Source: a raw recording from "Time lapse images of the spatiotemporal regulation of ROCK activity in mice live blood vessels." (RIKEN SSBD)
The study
Subcutaneous arterioles of living mice were imaged by two-photon microscopy before and after focal laser ablation, used as a vasospasm model. Separate movies report ROCK, ERK, PKA or calcium.

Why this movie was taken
It is one of several calcium recordings, collected to follow smooth-muscle calcium around ablation. R-GECO1 and hyBRET-ERK are switched on by Tagln-Cre; no drug is listed. Top: magenta, R-GECO1 (outside muscle possibly tdKeima or autofluorescence); green, reference (hyBRET-ERK plus collagen-like fibres). Bottom: magenta/green ratio relative to baseline, blue 0.5, cyan 1, green 1.5, yellow 2, red 2.5; higher means more calcium. Channel identities are inferred. One optical plane, 179 x 89 µm, 1.13 s per frame, 0 to 155 s. Frames 1-25 are baseline; 26-39 are black, with ablation inferred in this gap; imaging resumes at frame 40 (44 s). Saved target: 51% across, 68% down. Two raw frames are averaged per frame, with smoothing and no motion or focus correction. Ratios are uncalibrated, unreliable in burned tissue and flowing blood, and sensitive to focus.

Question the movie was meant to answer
Do smooth-muscle calcium signal and vessel shape differ before and after ablation, and if so where and when?

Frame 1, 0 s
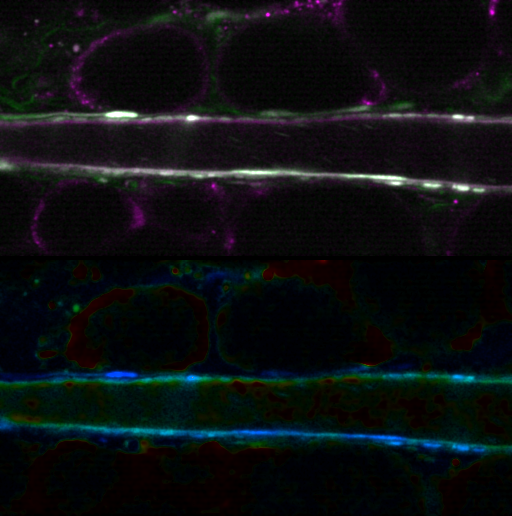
This is a subcutaneous arteriole in a living mouse, sliced lengthwise by the optical plane so that its wall appears as two thin lines around an open lumen. Smooth muscle cells normally wrap around such a vessel like hoops, so each is cut across its short dimension, which fits the beaded, segmented wall signal carrying both R-GECO1 and hyBRET-ERK. The large dark profiles pressed against the vessel are probably adipocytes, their lipid unlabelled, with collagen-like fibres between them.

In arteriolar muscle generally, calcium entry and store release activate myosin light-chain kinase through calmodulin, tightening the hoops; ROCK sustains tension by restraining myosin phosphatase. Focal ablation will test whether local injury raises calcium and narrows the vessel, and how far any response spreads. The saved target falls on the wall opposite the two large adipocytes, about midway along.

For now the vessel is uninjured and open, with a smooth lumen roughly 15 to 24 µm wide and no local constriction. Faint oblique streaks in the lumen suggest moving blood cells. Most muscle reads at or below the baseline ratio, so no calcium surge is evident; differences between segments may reflect reporter levels or focus. High ratios around adipocytes and in dim blood do not report muscle calcium.

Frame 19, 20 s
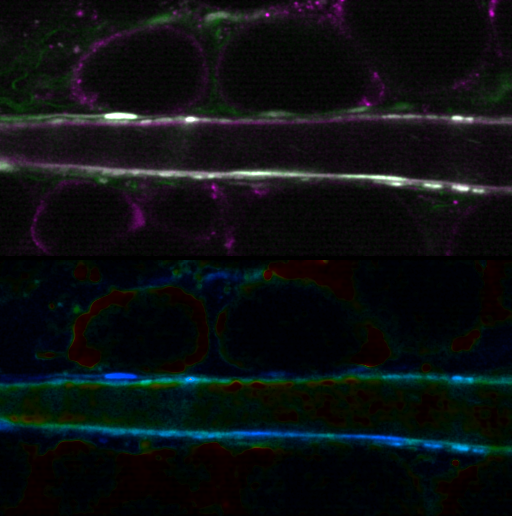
The arteriole holds a steady resting tone for these 20 seconds: its muscle neither tightens nor relaxes visibly, and the walls keep the same spacing apart from drifts of less than a micrometre, which tissue motion could explain. The R-GECO1 ratio in the muscle stays at or below baseline, with no lasting rise in any segment and no wave passing from cell to cell. Steady tone probably rests on low, sustained calcium together with ROCK's restraint of myosin phosphatase, though neither is measured in absolute terms here.

In many arterioles, rhythmic vasomotion cycles about every ten seconds; none is evident here, though slower cycles could be missed. A faint band crossing the lumen from one bright wall cell is probably a muscle hoop just outside the focal plane, supporting the circumferential arrangement; its flicker is not a calcium event. Streaks in the lumen keep changing place, consistent with continuing blood flow.

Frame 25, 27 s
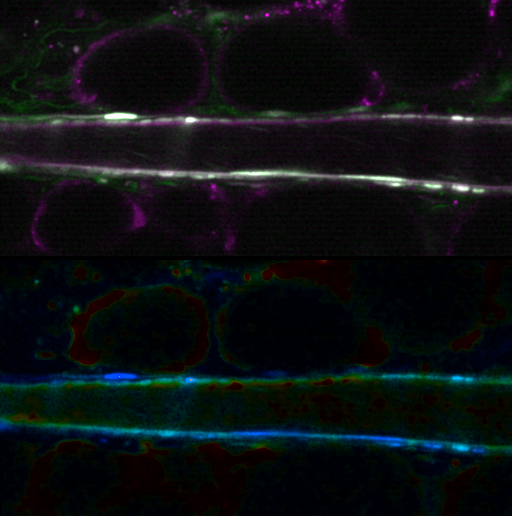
The arteriole reaches the end of its baseline with its tone unchanged: the walls keep their spacing, and no muscle segment shows a sustained rise in the R-GECO1 ratio, including the stretch of wall at the saved target. Constriction or raised calcium after the gap would therefore not simply continue a trend already under way, though 27 seconds cannot exclude slow spontaneous changes.

The faint band between the walls strengthens and fades, and weaker bands now show near the bright wall cells farther along. These are probably more muscle hoops grazing the focal plane as the tissue shifts slightly, which supports the circumferential arrangement rather than a calcium event.

One very bright, elongated cell lies along the vessel just outside the beaded muscle layer. Its position and orientation suggest a reporter-expressing adventitial cell rather than a typical hoop, so its low ratio may not represent muscle calcium. Changing streaks in the lumen suggest that blood is still flowing.

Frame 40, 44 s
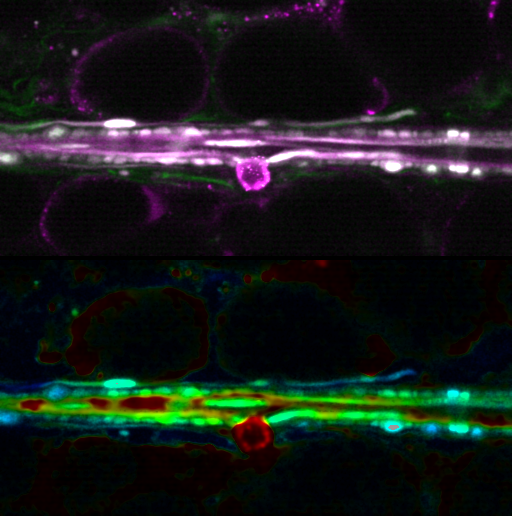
The arteriole has constricted hard during the unseen 17 seconds: muscle on both sides has drawn inward, reducing the wall spacing from about 18-24 µm to 10-12 µm and leaving only a slit of lumen. Muscle profiles are now thick, rounded beads, as expected when hoops shorten. The R-GECO1 ratio has risen along the whole visible vessel but most near the wound: muscle flanking and facing it reads about 1.2-1.5, against 0.75-1 in the same places before, while muscle 60-80 µm away reads only about 20-30% above its own resting value, although the vessel there is just as narrow. Calcium-driven contraction probably spread between coupled cells, though pressure loss through a breach could contribute.

At the target, the wall is interrupted by a punctate, bulging sphere, probably burned tissue or a cavitation bubble; its ratio is not calcium.

Lengthwise cells now line the lumen inside the beads, so earlier wall readings likely mixed two layers. Their place and orientation suggest endothelium, but this Cre marked no endothelial cells in mouse heart (PMC9263136), so their identity is uncertain. The outer bright cell stayed near the adipocytes as muscle pulled away, supporting an adventitial position; its ratio also rose.

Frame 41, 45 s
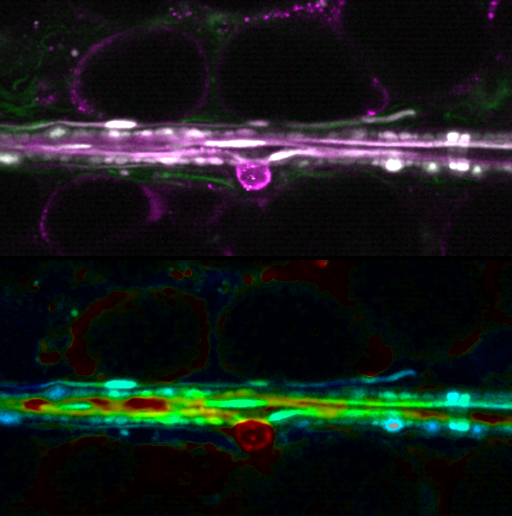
The arteriole is still constricting. About 70 µm along the vessel from the injury, the paired bright muscle profiles on opposite walls move toward each other by roughly 2 µm in about one second, while the adipocytes and the outer bright cell stay nearly in place. Both walls moving inward argues against sideways tissue drift. On the opposite side of the injury the vessel was already narrow and does not close further.

This later narrowing comes as R-GECO1 is already easing: the distal muscle slips to ratios of about 1.0-1.1, which is still some 20% above its own resting value of 0.8-0.95. Force in smooth muscle lags calcium, so this closure probably follows a larger calcium rise whose peak was lost in the gap; calcium sensitization through ROCK or a fall in pressure may add to it, and neither is measured here. The faint band joining the paired profiles is clearer, consistent with shortening hoops that thicken into the focal plane.

Near the injury the muscle ratio holds around 1.1-1.4. The highest values lie in the lining and lumen, so they should not be read as muscle calcium. The sphere persists without visible repair of the wall.

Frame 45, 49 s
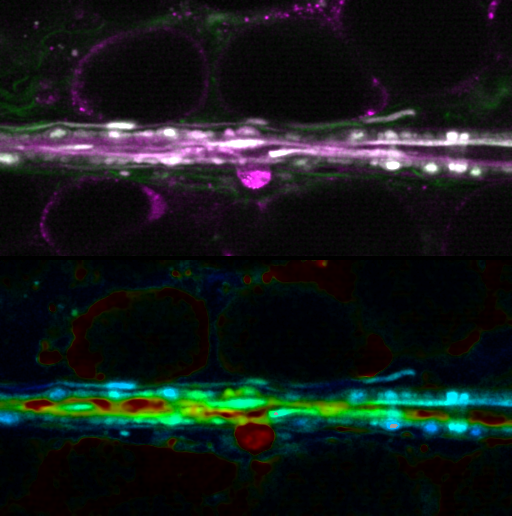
The arteriole reaches its tightest point and begins to ease on one side while the muscle calcium signal starts to fall back toward the injury. The paired distal profiles close a little further, to about 9 µm near 46 s, and then move apart steadily to about 10.5 µm by 49 s, so the constriction peaks here within seconds of imaging resuming. The vessel on the other side of the wound stays shut.

Away from the ablation, several muscle profiles drop from ratios of about 1.1-1.2 to near or below 1, and those farthest away are back at their own resting level. The outer bright cell's ratio falls too. Muscle on the wall opposite the injury holds around 1.3-1.6. Calcium is probably being pumped out or back into stores faster than it enters in the distant cells, with continued injury signals sustaining it locally. A focus shift may contribute, since some profiles brighten and sharpen as their ratio falls.

Narrowing that outlasts raised calcium would fit slow relaxation or ROCK-supported calcium sensitization, but low pressure remains possible. The hollow sphere at the wound fills in and becomes flat-topped, consistent with a collapsing bubble or settling burned debris, rather than repair.

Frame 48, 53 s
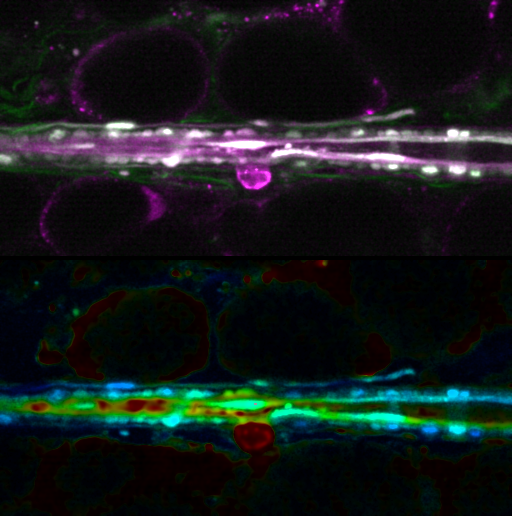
The arteriole starts to ease on one side of the wound but stays tightly constricted on the other, while muscle calcium keeps ebbing in most cells. About 70 µm from the injury the opposite walls part steadily from about 10.5 to 12.4 µm, and a clear slit of lumen reappears. Roughly 1.3 µm of this comes in one step between 51 and 52 s, when the lengthwise lining cells sharpen and other cells change brightness, so refocusing adds to that step; the movement before and after it favours real relaxation as calcium falls. The other side does not widen.

Muscle profiles flanking the wound that read about 1.0-1.2 drop to about 0.9-1, and more distant ones are at or near their own resting values. Only a few cells on the wall opposite the wound hold near 1.5, so the remaining calcium signal is increasingly local, probably sustained by injury signals.

The wound sphere looks hollow again, so its earlier filling need not mean collapse. A small knob on the lining beside it could be a bleb or adherent blood cell.

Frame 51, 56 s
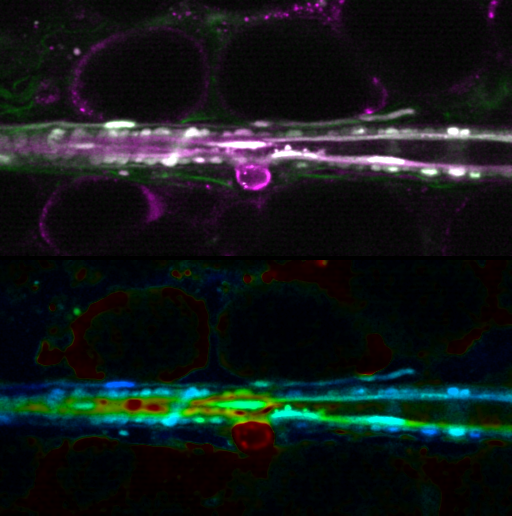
The arteriole goes on relaxing slowly on one side of the wound, and the lining cell beside the wound is now probably blebbing. Opposite walls on that side part by about 1-1.6 µm in three seconds, to about 14 µm some 70 µm from the injury, following the fall in muscle calcium by several seconds; the other side stays shut at about 12 µm. The R-GECO1 ratio slips a little further in the lining and most muscle, while muscle opposite the wound remains highest, near 1.3-1.5. Most of the narrowing still outlasts the calcium rise.

On the lining, the single knob seen earlier persists and is joined by several more, which become distinct over about two seconds as 1-2 µm bumps projecting into the lumen along some 15 µm of its surface. They carry both reporters at ratios close to the cell's own, favouring membrane blebs over adherent blood cells, although labelled platelets are not excluded. In injured cells generally, blebs form when membrane detaches from the cortex and cytoplasm is pushed outward, often by ROCK-driven contraction; that cause is not tested here.

On the more closed side, an oblique hoop grazing the focal plane becomes clearer, probably through focus rather than fresh contraction. The sphere is still hollow, without visible repair.

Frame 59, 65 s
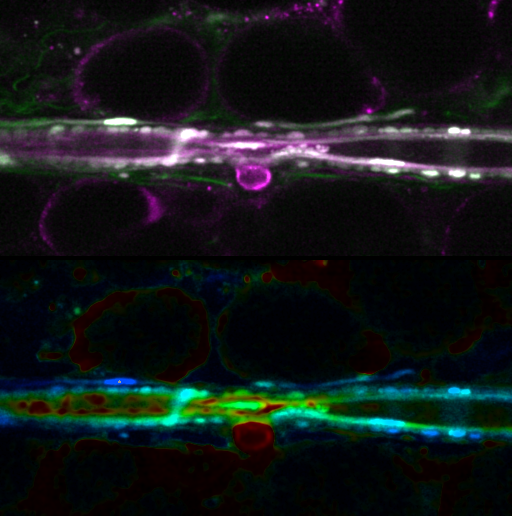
The wounded arteriole stays constricted until 64 s, and then its more closed side begins to open, while blebbing of the injured lining cell probably becomes more extensive. From 61 to 64 s, parallel hoops cross that side, direct support for circumferential muscle. At 65 s they largely give way to lumen as opposite walls part by about 1.5 µm, and the outer bright cell moves outward by about 0.7 µm while the adipocytes stay within 0.1 µm. Displacing a neighbour points to real distension, probably by returning blood pressure, though refocusing toward the midplane may help to hide the hoops.

The lining's separate knobs give way at 65 s to a foamy cluster of 1-2 µm spheres, which extends farther from the wound and crowds the slit between the linings. Because this comes in a single step, a shift in the plane or of the cell itself probably exposed part of the cluster rather than it all forming in a second. It could partly obstruct flow, and adherent labelled platelets remain possible.

Muscle on the opening side changes by less than 0.1 in ratio in that step and stays near its resting level, so no new calcium wave appears. Muscle opposite the wound remains raised, and the wound sphere persists without visible repair.

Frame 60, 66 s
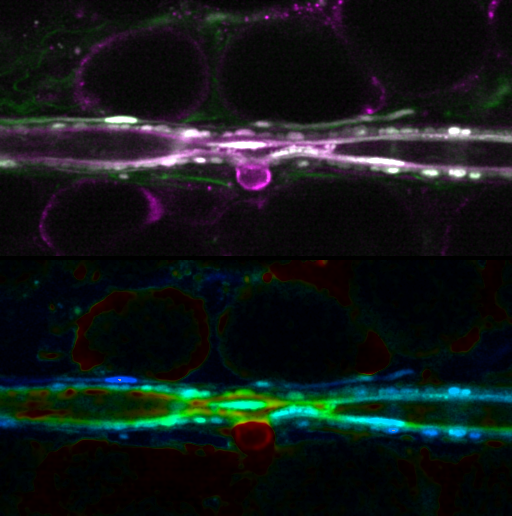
The arteriole's formerly more closed side is being inflated while the wound stays tightly pinched. Muscle on opposite walls there moves apart by about 2.5 µm in one second, and the lining forms a clear slit about 10 µm wide that tapers toward the injury. The outer bright cell is pushed outward again, by about 0.7 µm, while adipocytes and fibres away from the vessel hardly move, so returning blood pressure stretching the wall is likelier than refocusing, although the fading hoop shows that the plane may also have shifted slightly.

The segment just beyond the wound on the other side does the opposite: its linings draw together around the bleb-like cluster and its muscle spacing falls to about 9 µm, roughly 1 µm less than two seconds ago, while the vessel farther along holds near 14 µm. Pressure is therefore probably rising on one side of the pinch only.

R-GECO1 shows no new muscle surge: profiles opposite the wound remain raised, and the reopening muscle stays near its resting ratio. The bleb-like cluster loses distinct spheres, more likely through compression or focus than resorption. The wound sphere persists.

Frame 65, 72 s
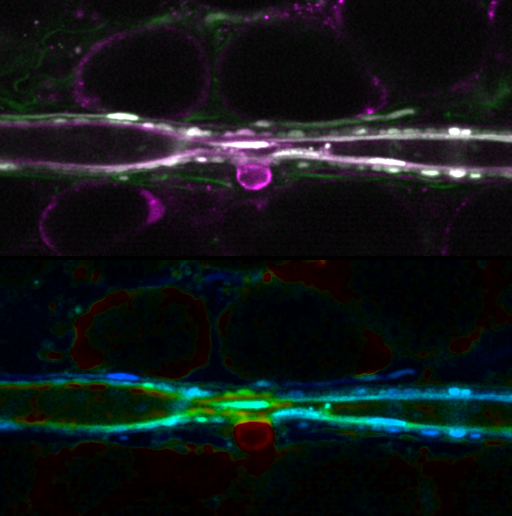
The arteriole is filling with slow-moving blood on one side of the wound while a tight segment holds at the injury. On the formerly more closed side, opposite walls part by another 2.5 µm or so over about five seconds, to about 18.5 µm, close to their pre-injury spacing, and the outer bright cell is pushed about 1 µm outward. Two faint bodies in that lumen creep toward the wound at roughly 2.5-3.6 µm per second and stay compact instead of smearing into streaks, so blood is advancing toward a nearly closed pinch and this side is probably upstream. In isolated arterioles a rise in pressure likewise distends the wall before muscle responds (PMC8339585).

Beyond the pinch a faint body hardly moves and the far walls keep their spacing near 14 µm; the segment next to the wound merely regains the width it had just lost.

R-GECO1 in the reopening muscle is already at about its resting level and the lining slips toward 1, so the wall yields to pressure after its calcium has fallen; muscle opposite the wound stays near 1.4-1.5.

The foamy cluster is reduced to a few small bodies, including one about 2 µm across. Blebs may have retracted, detached or left focus. The wound sphere persists.

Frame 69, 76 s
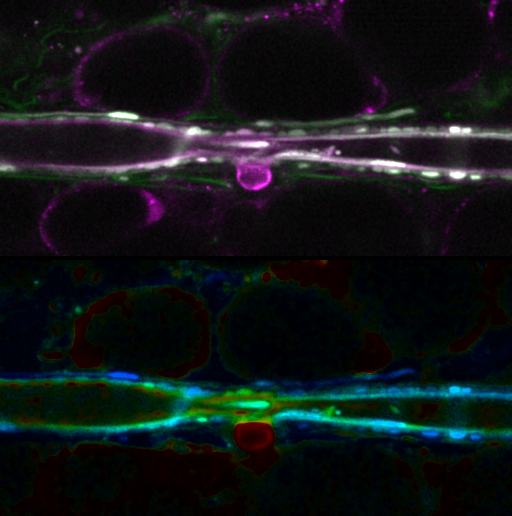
The arteriole probably continues to relax gently on both sides of the wound while the injured segment remains pinched. Muscle profiles farthest along the narrower side move apart by roughly 1 µm over four seconds, the first widening there since the other side filled, and the other side gains about 0.5 µm. The hoop band joining those profiles does not fade, so this widening is less easily blamed on refocusing and favours yielding to luminal pressure that is beginning to pass the pinch.

Near the wound, the small body on the lining appears tethered: its bright head projects into the lumen at 72-73 s, then swings 3-4 µm away from the injury and toward the wall by 76 s, leaving a stalk-like base. Blood forced through the pinch from the filled side could bend a bleb or adherent platelet this way, though its identity remains unproven. Small bright bodies farther along the lumen at 74 and 75 s, and a slender one at 76 s, are each seen only once, as passing cells or shed fragments would be.

R-GECO1 shows no new surge; muscle opposite the wound stays near 1.4-1.5 while distant muscle remains near or below 1. The wound sphere persists.

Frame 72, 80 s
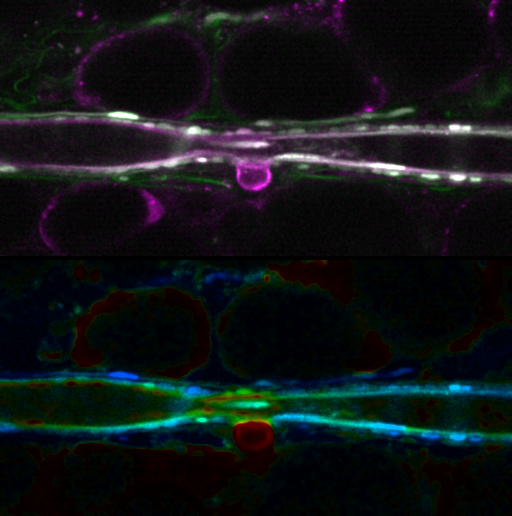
The arteriole keeps reopening on the narrower side of the wound. Far along that side, paired muscle profiles part by another 1.5 µm or so, gradually over four seconds, while the pinch itself gains only about half a micrometre. Distal muscle does not change in R-GECO1 ratio and already sits at its resting level, so this is probably muscle yielding to luminal pressure after its calcium has fallen rather than a fresh calcium-driven relaxation. Some lining near the wound slips from slightly above baseline toward 1. Muscle opposite the wound remains raised, near 1.4-1.5, so sustained local contraction may hold the pinch, although direct tissue damage could do so too.

The tethered body on the lining keeps its head at 78 s, dims at 79 s and is no longer distinct at 80 s, when faint granular material lies across the nearby lumen. The bleb or platelet may have broken up or been carried off, but surrounding fibres brighten in the last step, so refocusing could hide it and reveal the granules. The slender body downlumen is gone by 78 s, consistent with something passing in flow. The wound sphere persists.

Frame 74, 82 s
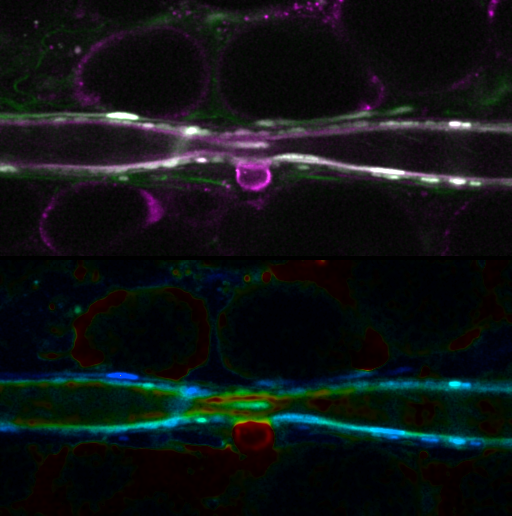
The arteriole's narrower side reopens faster, now over 1 µm per second, while the pinch at the wound holds. Far along that side, paired muscle profiles move apart from about 17 to 20 µm in two steps, both walls moving outward and the outer elongated cell pushed outward about 1 µm. This favours distension, although dimming fibres near the adipocytes show that focus shifts too.

Distal muscle calcium does not fall as the vessel widens; some profiles edge up toward a ratio of 1. Returning pressure stretching muscle already weakened by earlier calcium decline is therefore likelier than a fresh calcium-driven relaxation. The lumen's granules give way to fine oblique streaks at 81 s, consistent with blood moving through and clearing debris.

The lining near the pinch rises to roughly 1.5 or more on the wall opposite the wound. Endothelium can raise calcium when flow or stretch returns, but this strip dims and borders blood, so the rise is uncertain. The wound sphere persists.

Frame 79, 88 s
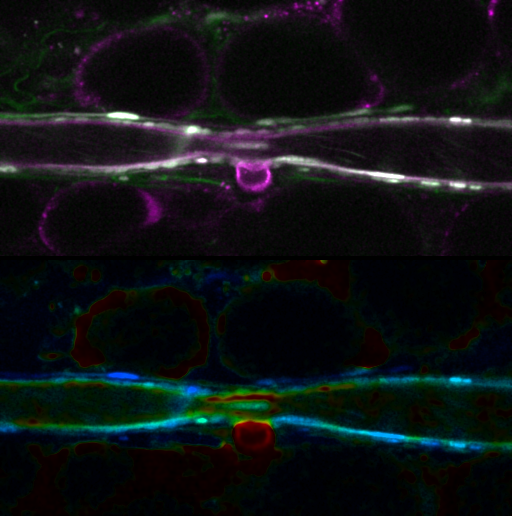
The arteriole's recovering side has reopened almost to its pre-injury calibre, while muscle at the wound keeps the vessel pinched. Far along that side, paired muscle profiles part from about 20 to 23 µm over six seconds, more slowly than just before, as both walls move outward. The other side stays near 17 µm. Slowing would fit muscle and matrix taking up the load as the wall approaches resting diameter, with returning pressure probably driving the stretch.

R-GECO1 shows no matching drop: distal muscle holds at or just below 1, so widening still follows the earlier calcium decline. The high ratio along the lining opposite the wound persists and briefly reaches farther along at 85 s before shrinking back; in this dim, blood-bordered strip, an endothelial calcium rise remains unproven.

Oblique streaks return from 84 s and become long and distinct on both sides by 88 s, suggesting blood moves on each side of the pinch; flow through it is likely but not directly shown. The wound sphere persists.

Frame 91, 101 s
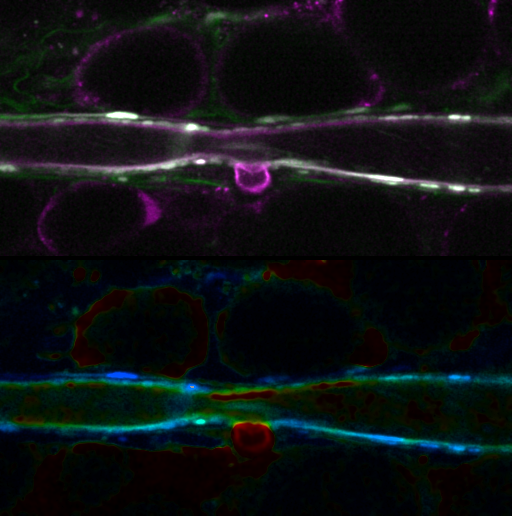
The injured arteriole is now letting go at the wound itself, while its faster-recovering side returns to about its pre-injury calibre. Over 13 seconds the paired bright muscle profiles beside the pinch part gradually from about 10.5 to 12 µm, and those far along the recovering side from about 22.5 to 25 µm; the other side barely changes.

The elongated body inside the pinch fades step by step. It was probably lining or muscle grazing the plane above or below the lumen, and would leave focus as the segment distends. The hoop band beside it also dims, so refocusing may exaggerate the opening.

Distal muscle slips slightly in R-GECO1 ratio, from near 1 to about 0.8-0.9, so lower calcium may now assist pressure-driven widening, though focus or bleaching could contribute. Muscle opposite the wound stays near 1.4, so relaxation there precedes any clear calcium recovery. A faint tuft on the lining at 92-94 s, perhaps a bleb or platelet, does not last. The wound sphere persists.

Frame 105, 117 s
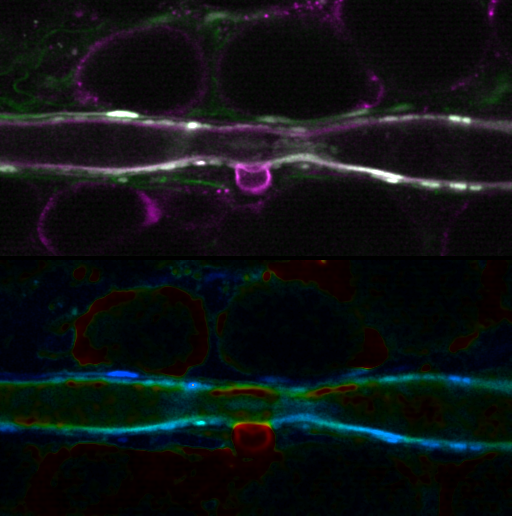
The arteriole narrows abruptly beyond the wound just as a granular mass comes to span its lumen. Granules gather on the lining from about 109 s, stay low against the wounded wall until 115 s, reach across the lumen at 116 s and fill it by 117 s. In the same two steps opposite walls about 16 µm from the wound move inward from about 14 to 9.5 µm, and the whole visible vessel on that side follows, its far muscle closing from about 25.5 to 23.4 µm. The vessel on the other side does not narrow, and has gained about 1 µm beside the wound since 101 s.

Simultaneous narrowing all along one side, with upstream calibre held, is what a plug would cause by cutting off the pressure that distends the wall beyond it, so passive recoil is likelier than fresh contraction. Activated platelets also release thromboxane and serotonin, which contract muscle, and the deeper waist at the mass leaves some local contraction possible. The granules may be platelets or blebs.

R-GECO1 shows no surge at the waist or farther along, where muscle and lining read about 1 or below, so renewed calcium entry is unsupported. The wound sphere persists.

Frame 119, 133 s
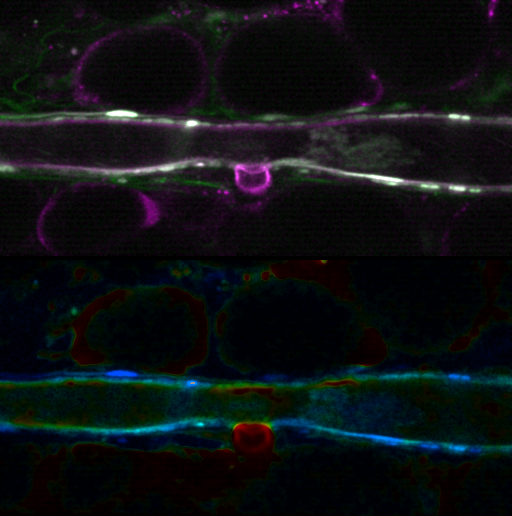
The arteriole beyond the wound springs open again within seconds while a probable platelet thrombus grows along it. The waist is narrowest, about 8.5 µm, at 119-120 s, is back to about 12 µm by 122 s and exceeds 14 µm by 127-129 s; the far muscle on that side returns from 22 to 25 µm by 122 s. A smaller dip of about 1 µm passes along this side at 131-132 s, as the mass again reaches the opposite wall. The vessel on the other side does not narrow, and gains about 1 µm near the wound.

The granular mass loosens from the opposite wall as the vessel reopens, then spreads away from the wound into a loose, lobed plug nearly 40 µm long. This growth makes blebs unlikely to account for most of it. Platelets favour the decelerating flow beyond a stenosis (PMC6763557), which fits blood running from the wound toward this side. Narrowing that comes and goes with the plug's reach across the lumen favours lost and restored pressure over platelet mediators acting on muscle, although the mass sometimes spans the plane without narrowing, so it probably leaks.

R-GECO1 in this muscle stays near or below 1, so no calcium surge accompanied the brief narrowing. The wound sphere persists.

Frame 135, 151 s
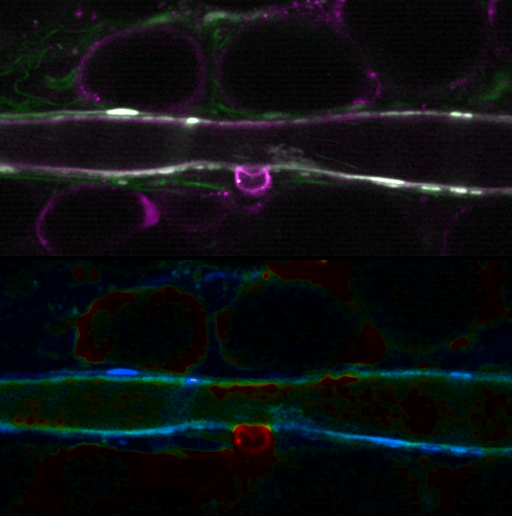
The wounded arteriole sheds its plug into the flow, rebuilds a second and sheds that too, probably as platelet thrombi. At 134 s the nearly 40 µm mass smears into long strands across the lumen out to the edge of view, and by 136 s only small knobs remain beside the wound, so blood has carried it away from the injury; this shows flow running from the wound toward this side. A new mass grows from the knobs, spans the lumen at 139-140 s, slides downstream at 143 s and is gone by 144 s, and a small tuft is forming again by 151 s. This regrowth makes adherent platelets likelier than blebs for the earlier clusters too.

The vessel beyond the wound narrows by about 3 µm at 139-140 s as the second mass spans it, recovers partly by 142 s, dips again at 143-144 s as the mass breaks away, and reopens fully by about 147 s. The vessel upstream shows no such dips and keeps widening by 1-2 µm beside the wound. Repeated one-sided narrowing with each blockage strengthens pressure loss beyond a plug as its cause.

R-GECO1 shows no surge with these dips. Muscle opposite the wound stays mildly raised without a clear decline. The wound sphere persists.

